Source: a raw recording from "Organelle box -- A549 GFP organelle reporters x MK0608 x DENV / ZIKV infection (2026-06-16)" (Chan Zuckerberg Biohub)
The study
Live A549 human lung adenocarcinoma cells carry one GFP organelle marker (SEC61B, TOMM20 or G3BP1) and one mCherry virus reporter. Wells combine no infection, dengue or Zika virus with the replication inhibitor MK-0608 or its solvent DMSO, and are imaged in 3D every 6 h by spinning-disk confocal.

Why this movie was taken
It is one of 16 fields of the Zika plus DMSO condition with the G3BP1 marker; companion wells are Zika plus 30 µM MK-0608 and uninfected cells with either treatment. It was not chosen for what it shows. Top left: GFP-G3BP1 (stress granule marker), maximum projection that may miss part of the cell depth. Top right: label-free phase, one plane. Bottom left: mCherry pAL17, a Zika translocation sensor; from general knowledge, such sensors are ER-anchored and can enter the nucleus when cut by viral protease. Bottom right: merge, GFP green, mCherry magenta. Four frames at 0, 6, 12 and 18 h after the first; filming began a few hours after virus addition (exact time and dose not given). 0.353 µm per pixel; gamma 0.7, fixed contrast, bright parts can saturate; no bleaching, drift or focus correction. Cells may move, divide or detach unseen between frames.

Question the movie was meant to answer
Do the distributions of G3BP1 and the Zika sensor, or the cells themselves, change over 18 h in this well, and if so, when and in which cells?

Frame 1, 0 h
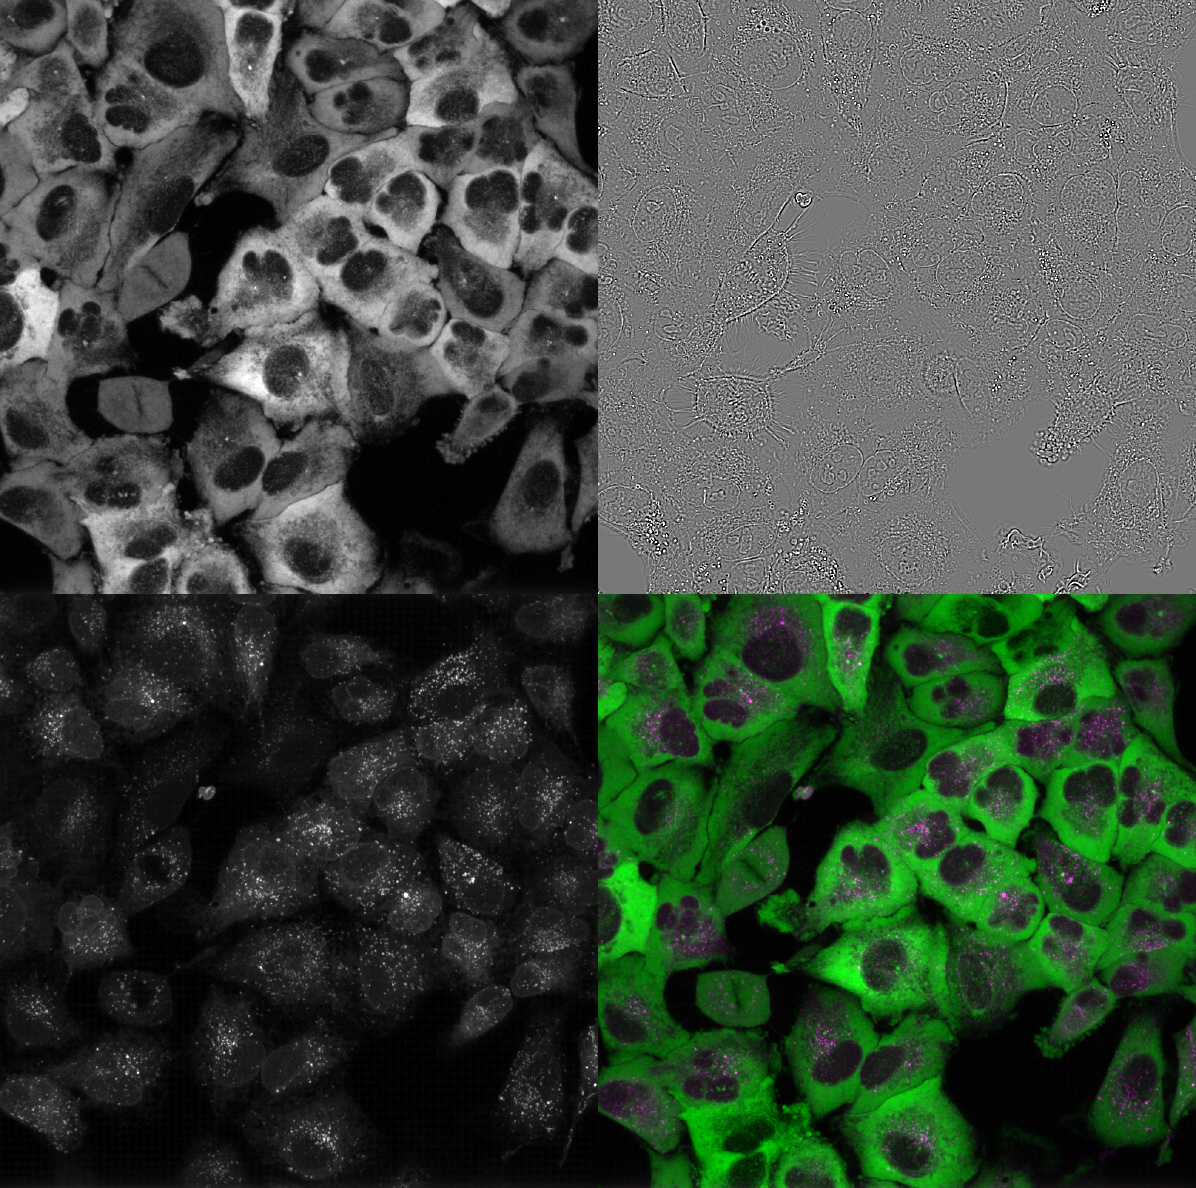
These A549 lung epithelial cells carry a reporter for each side of the infection. G3BP1 is an RNA-binding protein that normally circulates through the cytosol. When translation stalls, it condenses with untranslated mRNA into stress granules, a response Zika is known to dampen in other work (PMC6613768). The sensor should stay on the ER, where Zika translates and replicates, until viral protease releases it to the nucleus. DMSO leaves replication unblocked, so this well asks whether either protein relocates as infection proceeds.

At this first time point G3BP1 is still mostly dispersed: it fills the cytoplasm and is excluded from interphase nuclei. The few small puncta beside scattered nuclei are no sign of stress, because uninfected DMSO cells carry them too. The sensor lies in perinuclear puncta over a faint reticular haze, and no nucleus stands out as strongly filled. Uninfected cells show the same puncta, so they belong to the reporter's baseline, whether ER-derived, lysosomal or aggregated.

The population is cycling: two cells hold metaphase plates, seen as dark bars with G3BP1 all around because the nuclear envelope has broken down. Many other nuclei are lobed or kidney-shaped, often cupping a G3BP1-poor zone. Zika replication compartments can indent nuclei (PMC8699624), but about half of the nuclei are lobed in uninfected wells as well, so here the shape is mainly a trait of this cell line.

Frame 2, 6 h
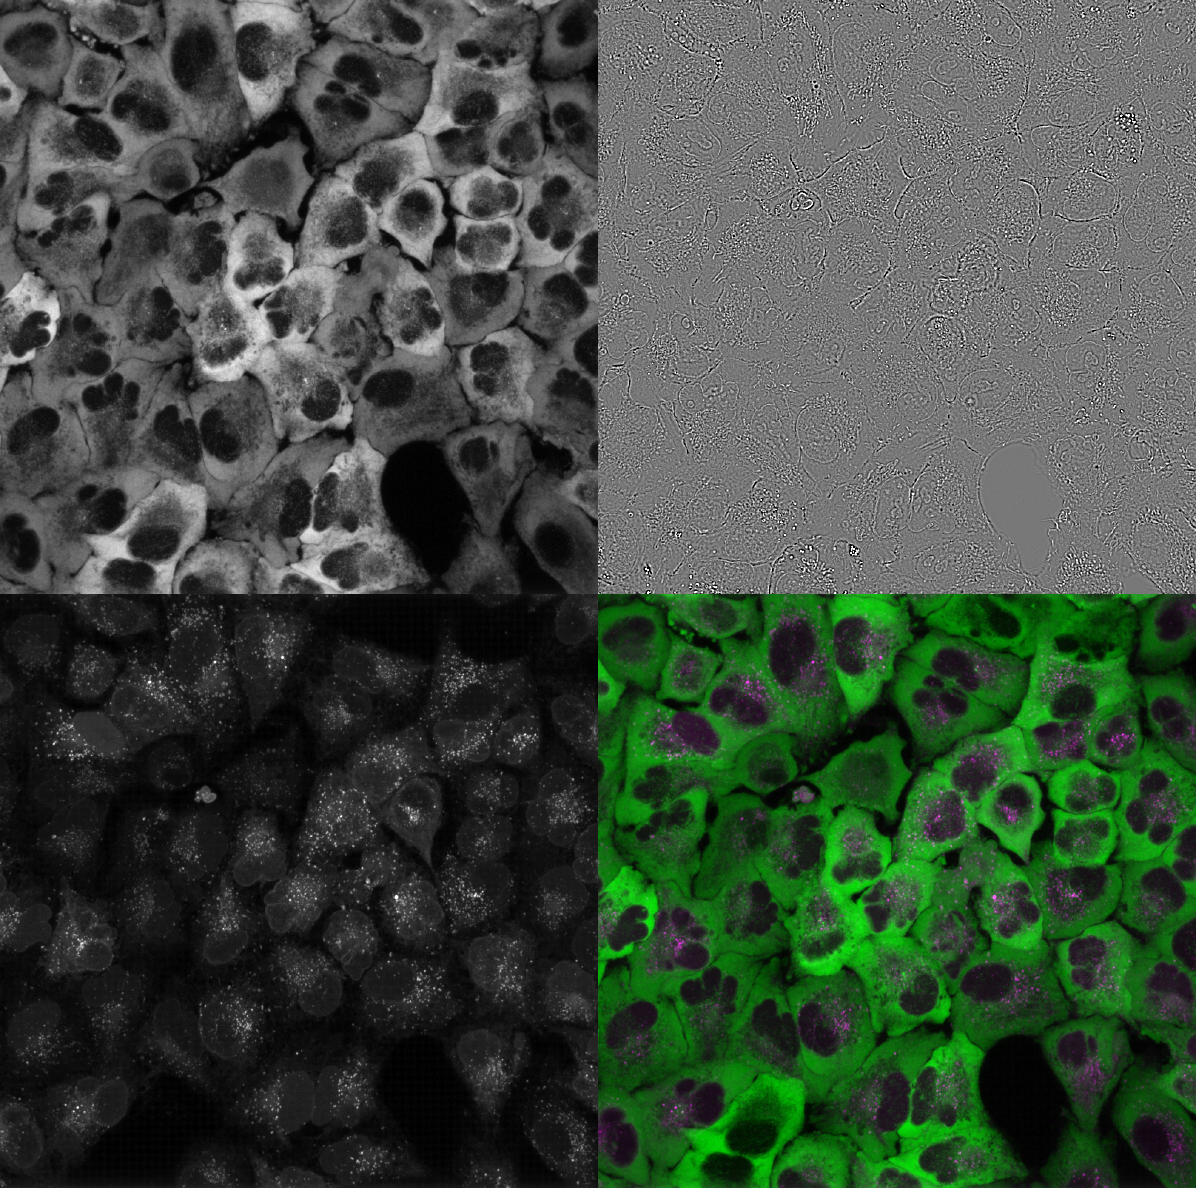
The cells are still growing and spreading, with no sign yet of cytopathic collapse. The gaps of 0 h have mostly closed, from about 13% to 4% of the field, leaving one large smooth-edged hole. The two spiky cells seen in phase at 0 h were the metaphase cells, rounded up on retraction fibres as dividing cells normally are, so their loss marks exit from mitosis rather than recovery from damage. Their daughters cannot be traced across a 6 h gap, but two cells beside the closing gap hold G3BP1 within a poorly cleared nucleus, as cells can just before or after division.

G3BP1 remains dispersed in the cytoplasm, with only the sparse puncta of 0 h, so stress granules have not assembled broadly. That fits either little stress or viral suppression of the response.

The sensor stays mostly in perinuclear puncta, and the average nucleus holds no more of it than at 0 h. One cell now has a nucleus filled fairly evenly with sensor, a candidate for protease release, and its G3BP1 is still diffuse. Several other nuclei show only a faint haze, as do uninfected ones.

Many nuclei remain lobed around a granular, G3BP1-poor zone, some deeply. Uninfected cells show this too, so it cannot be read as pressure from replication compartments.

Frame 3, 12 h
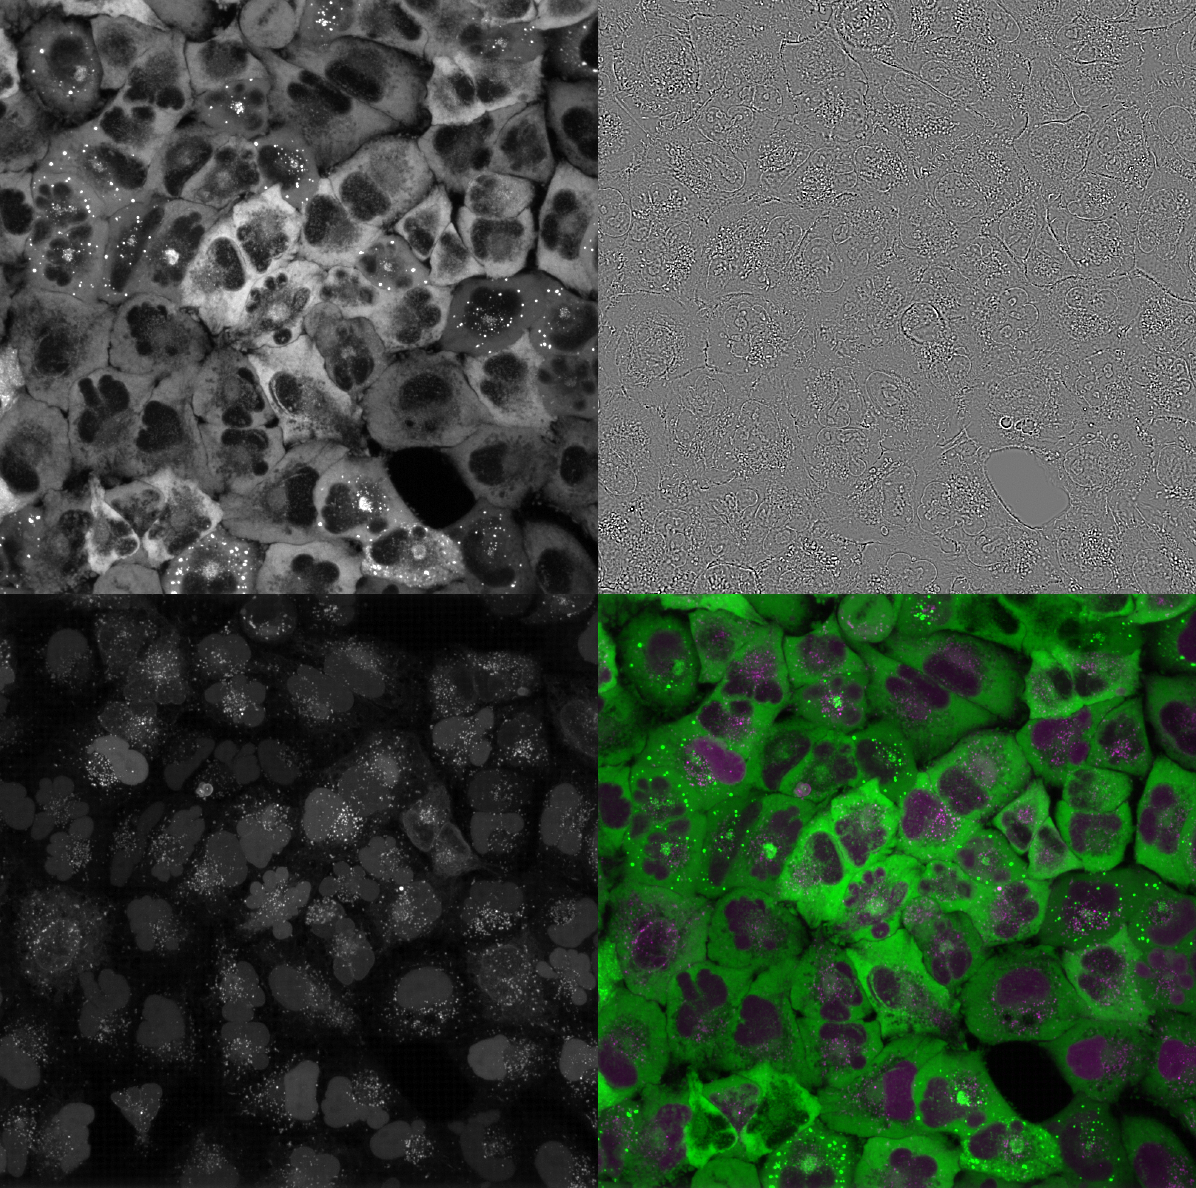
Between 6 and 12 h both reporters relocate. The sensor has left the ER for the nucleus in most cells: lobed and smooth nuclei alike now fill evenly with sensor, although perinuclear puncta persist. This fits widespread cleavage by viral protease, and so spreading infection; uninfected fields show no such shift. The brightest nucleus is probably the 6 h candidate. Roughly ten cells still keep their sensor mainly in the cytoplasm, among them two small adjoining ones, perhaps new daughters. Division continues: a rounded cell holds a metaphase plate with its sensor outside the chromosomes.

G3BP1 has condensed into bright cytoplasmic granules in about twenty of nearly seventy cells, several with a dimmer cytosol, as expected if dispersed protein is recruited. They could be stress granules. But in A549 cells double-stranded RNA can activate RNase L, which gathers G3BP1 into smaller, rounder bodies and blocks true stress granules (PMC7008361), and these are mostly small and round. G3BP1 alone cannot separate the two, nor show whether viral suppression has failed.

Many neighbours have sensor-filled nuclei but no granules, so sensor release alone does not predict condensation. The 6 h candidate fits that order: diffuse G3BP1 then, granules now.

Some granule-bearing cells also gather G3BP1 in a clump within the zone their nucleus cups, and a few granule-free ones hold a fainter, smooth disc there. In other work G3BP1 colocalises with Zika double-stranded RNA (PMC6613768), but viral RNA is not labelled here. The sheet remains intact around its old hole.

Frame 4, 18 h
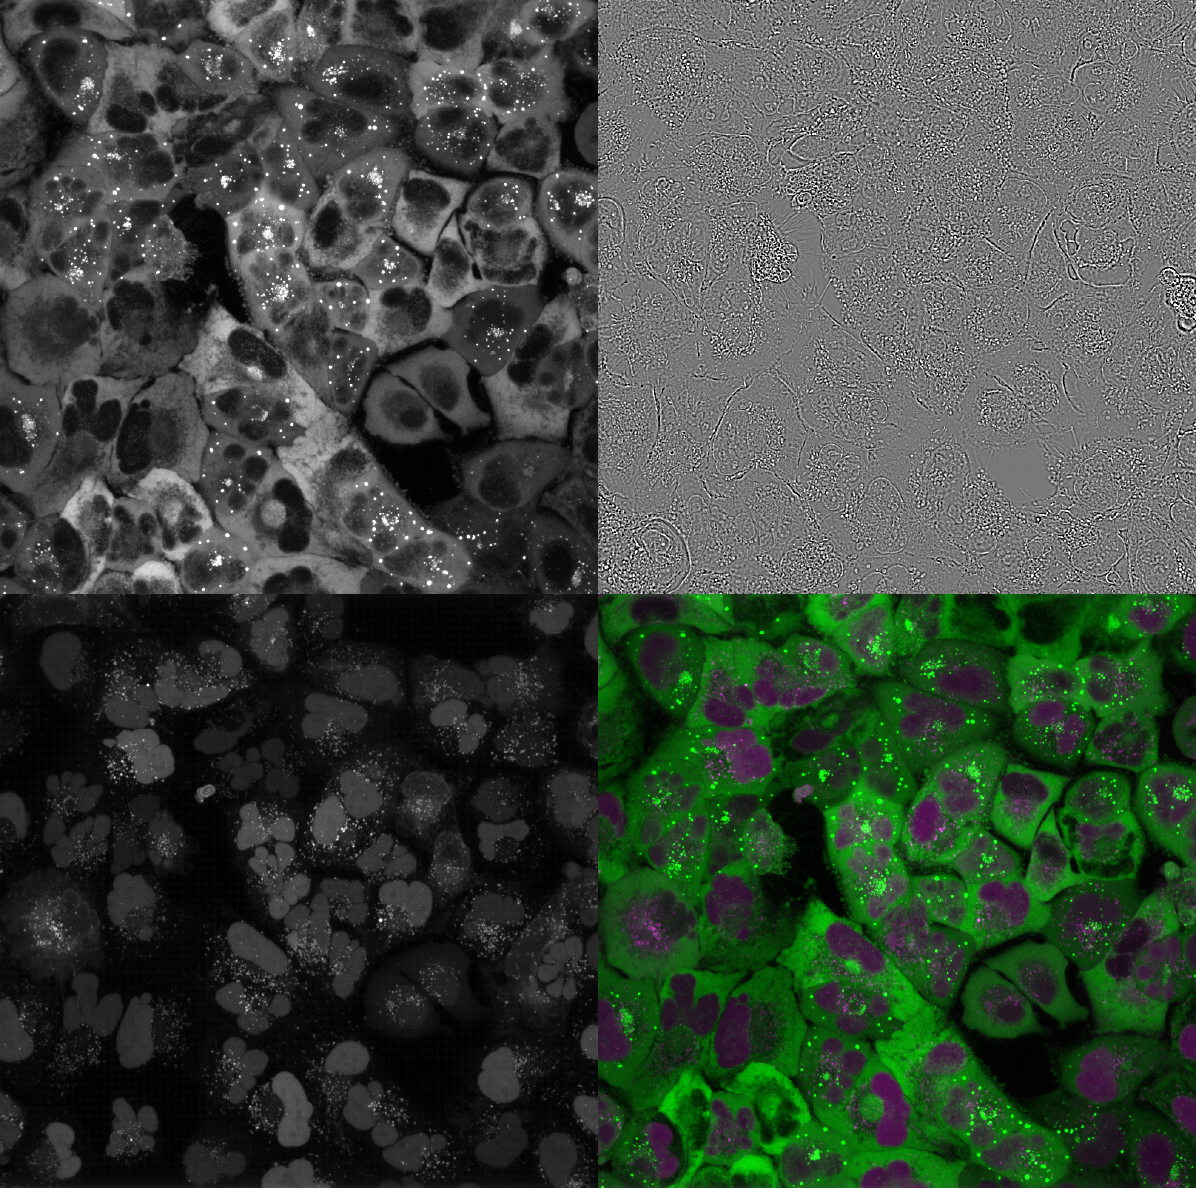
G3BP1 condensation has spread and the sheet is beginning to fail. Granules now occupy more than half of the cells, roughly forty of nearly seventy, including many that were diffuse at 12 h; uninfected cells at this time have none beyond their baseline puncta. Cells that already had granules generally still do, so assembly is sustained or repeated. Many granules crowd into the zone cupped by the nucleus. In other work on A549 cells, Zika replication vesicles cluster at the microtubule-organising centre (PMC13288479), so the two explanations for this site need not compete. Some cells with sensor-filled nuclei still lack granules. One holds a smooth G3BP1 ball in its nuclear cup, probably the faint disc of 12 h, now as bright as the cytosol around it.

The sensor remains nuclear in most cells. A pair beside the old hole, probably daughters of the large cell there at 12 h, instead has weak sensor throughout the cytoplasm. G3BP1 is still incompletely cleared from their nuclei, as expected soon after division; mitosis may have mixed and diluted the nuclear pool.

A new gap has opened, crossed by fine retraction fibres, with a shrunken, rough-surfaced cell at its edge and a blebbing, phase-bright cell elsewhere. A smooth round cell with sensor puncta in a ring is probably just dividing. Uninfected and MK-0608 fields keep closing their gaps to this time, so early cytopathic damage from Zika is the likelier reading, though from few fields and a small gap.

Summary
A549 cells normally keep G3BP1 dispersed in the cytosol and the Zika sensor on the ER. In infected cells, viral protease should cut the sensor, letting it enter the nucleus, while stalled translation or RNase L activity can drive G3BP1 into granules. At 0 h, G3BP1 was almost entirely diffuse, the sensor lay mainly in perinuclear puncta, and two cells were in metaphase. By 6 h the sheet had nearly closed, and one nucleus had clearly filled with sensor. By 12 h most nuclei held sensor, and about twenty of nearly seventy cells had bright G3BP1 granules. By 18 h more than half of the cells carried granules, many gathered in the zone cupped by the nucleus. A new gap and a few shrunken or blebbing cells then suggested early damage, although most of the sheet remained attached. Probably protease activity spread first and condensation followed; 6 h sampling supports that order in one likely cell but cannot establish it in each.

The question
Yes, both distributions change. The sensor enters most nuclei between 6 and 12 h, after one clear candidate at 6 h. Roughly ten cells retain it in the cytoplasm at 12 h and a few at 18 h. G3BP1 condenses in scattered cells by 12 h and in more than half by 18 h, though some cells with nuclear sensor stay granule-free. The cells close gaps by 6 h, then a few retract or bleb by 18 h, while some still divide. A second field of this well repeats both changes. Three uninfected fields show neither. In one Zika field with MK-0608 both come about 6 h later: many nuclei fill only by 18 h, when several cells have granules. So the changes depend on infection and probably on replication, which the drug delayed rather than abolished. The movie answers only partly in which cells, because identities are uncertain between frames.

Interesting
1. Sensor release may precede granules. Many cells at 12 h have nuclear sensor without granules, the 6 h candidate gains granules only later, and the clearest cells with cytoplasmic sensor, including the probable daughters at 18 h, lack granules. These may be less infected, or mitosis may have reset both reporters. Confidence is moderate for the order, low for cause. In other work on A549 cells, Zika raises eIF2α phosphorylation only after 12 h, peaking at 24 h (PMC10653888), which suits a late response. Test by imaging every 15–30 minutes with tracking, then staining viral RNA.

2. The granules may not be stress granules. In A549 cells double-stranded RNA activates RNase L, which forms small round G3BP1 bodies and blocks true stress granules (PMC7008361). G3BP1 also gathers in the nuclear cup, as granule clusters or a smooth ball that was a faint disc 6 h earlier; this could be recruitment to replication sites, which cluster at the microtubule-organising centre in A549 (PMC13288479), or a different condensate. The location is clear, the identity is not. Test with RNase L-knockout and PKR-knockout cells, TIA1, dsRNA, NS3 and pericentrin staining, and cycloheximide, which should dissolve stress granules but probably not RNase L bodies.

3. Nuclei are lobed already at 0 h, and about equally in uninfected wells, so lobing is mainly baseline for these reporter cells. By 18 h lobing looks more frequent in two infected fields (about three quarters of nuclei against half in uninfected fields), so infection may deepen it. Confidence in the baseline is high, in the added effect low. Score nuclear shape with a nuclear envelope marker, including parental A549 cells.

